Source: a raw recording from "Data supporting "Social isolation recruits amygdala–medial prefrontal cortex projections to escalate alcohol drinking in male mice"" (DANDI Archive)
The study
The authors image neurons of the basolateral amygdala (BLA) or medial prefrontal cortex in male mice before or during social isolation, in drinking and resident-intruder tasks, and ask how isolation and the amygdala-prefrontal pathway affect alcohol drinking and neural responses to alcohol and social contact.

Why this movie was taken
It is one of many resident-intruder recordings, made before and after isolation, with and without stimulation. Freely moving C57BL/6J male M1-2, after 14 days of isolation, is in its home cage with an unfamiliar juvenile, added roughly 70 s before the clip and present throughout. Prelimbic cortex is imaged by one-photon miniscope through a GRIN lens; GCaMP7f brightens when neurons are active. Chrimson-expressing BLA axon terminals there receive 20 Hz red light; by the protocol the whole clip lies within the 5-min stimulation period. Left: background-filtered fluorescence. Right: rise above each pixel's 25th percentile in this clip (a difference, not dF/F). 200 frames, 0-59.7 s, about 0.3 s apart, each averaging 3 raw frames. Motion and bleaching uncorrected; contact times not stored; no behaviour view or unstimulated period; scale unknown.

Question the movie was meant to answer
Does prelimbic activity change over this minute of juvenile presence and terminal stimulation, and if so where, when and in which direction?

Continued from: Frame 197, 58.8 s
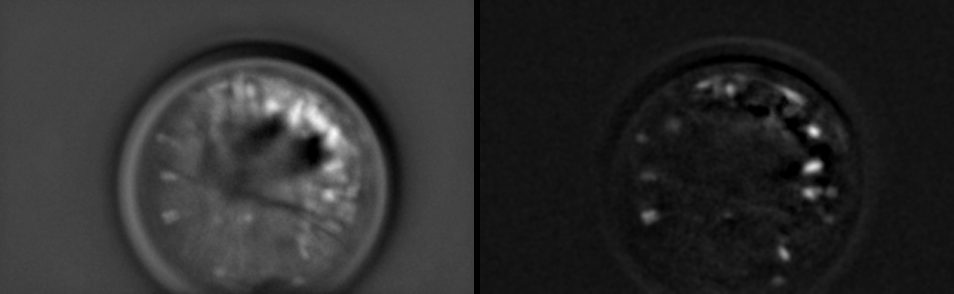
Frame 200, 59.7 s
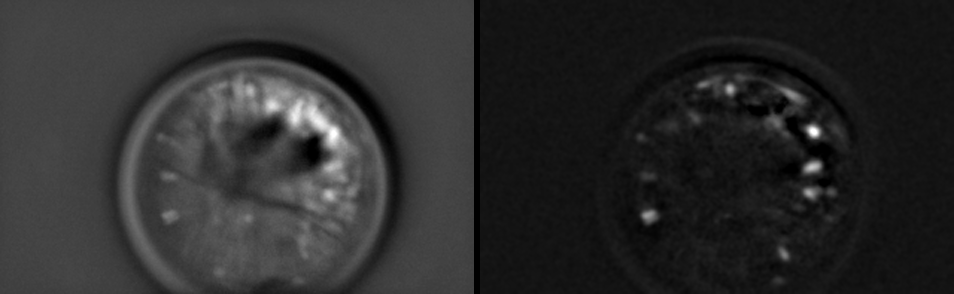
The prelimbic set ends the clip still sparse, with the lead returning to a neuron that led before. The source at the former dominant cell's site keeps brightening and is the strongest by 59.4-59.7 s, so it is probably spiking faster than its calcium is cleared. The compact neuron nearer the vessel dims slightly and its inner neighbour holds. The cell across the vessel also dims, perhaps as its firing slackens. The vessel outline sharpens at 59.4 s and is largely gone at 59.7 s, yet the leader stays bright, which supports a real rise. The opposite-margin cell is still climbing, so recruitment is not confined to the arc.

Over the minute, then, activity does change, but locally and in both directions: individual neurons rise within a second or a few and fade over several, mostly along the arc, without field-wide recruitment or shutdown, and some come back at the same site. Local excitation, inhibition and adaptation could produce this turnover, but without an unstimulated period or contact times, neither amygdala drive nor the juvenile can be credited.

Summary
Prelimbic pyramidal cells excite one another and are restrained by interneurons. In slices, BLA axons excite prelimbic cells directly and inhibit them through interneurons (PMC4804386), so constant input can raise some cells and silence others. GCaMP7f reports the resulting calcium with a lag.

Over this minute, a sparse set of neurons, mostly along one arc of the lens margin, kept changing membership. Two arc cells led at 0 s and both faded; a close neighbour of one took over at about 7-10 s and led to about 18 s. An inner-arc neuron was strongest by 20.7 s, then activity moved along the margin and across the vessel (21-27 s). One compact neuron dominated from about 28 to 36 s, while the active set shrank from roughly ten sites to three or four (33-42 s). Its neighbour took over from about 40 s, distant cells joined (40-46 s), and small groups near the vessel and at the arc's far end rose (46-54 s) as mid-arc signal faded. By 59.7 s the formerly dominant neuron led again. Signals rose within a second or a few but fell with time constants of about 4-8 s, so sustained climbs imply repeated spiking while mere persistence does not. Adaptation, inhibition and recurrent excitation are probable causes. Small tissue shifts (such as 11.7, 23.7, 33-35, 39 and 55-59 s) blur some events but are far smaller than the spacing of the cells.

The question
The movie answers this partly. Prelimbic activity does change, locally and in both directions. Neurons along the arc, beyond the vessel and at the opposite margin rise and fall at different times, without field-wide recruitment or shutdown; onsets were no more clustered than independent events would be. The best-supported changes are the rises at 7-10, 18-21, 21-24, 27-31, 38-46 and 57-60 s, and the sparse phase at 33-42 s. Net direction is unresolved: spatial filtering, bleaching and a baseline taken from the clip itself can hide steady activity or slow decline. Similar turnover, with similarly slow falls, appears in a clip from another mouse without stimulation and in this mouse before isolation, so turnover alone is not evidence of either effect. With no unstimulated period or contact times, no change here can be attributed to terminal stimulation or the juvenile.

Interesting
First, the lead repeatedly passed between close neighbours (7-10, 17-21 and 38-41 s). This could reflect local competition through shared interneurons, or independent bouts. I am fairly sure the neurons are distinct. Competition is not supported, because neighbours' time courses were no more opposed than time-shifted copies, though one minute is little data. Longer recordings and interneuron silencing would help.

Second, three separate neurons lie beyond the vessel. One was active at about 5-16 s, the next rose at about 22, 26, 40 and 48 s, and the farthest rose only at 58 s, all under nominally constant stimulation. Each may follow a changing social cue or its own adaptation. I am fairly sure of the bouts, but the cause is a guess. Synchronised behaviour video, with stimulation on, off and without a juvenile, would test it.

Third, activity favoured the arc while the lens centre stayed quiet. Denser amygdala input is possible, but the same mouse shows a similar arc before isolation, and the unstimulated mouse also shows activity confined to one side. Uneven expression, focus or lens position is therefore likelier. Post-mortem maps of GCaMP and Chrimson, and imaging at other focal depths, would distinguish these.

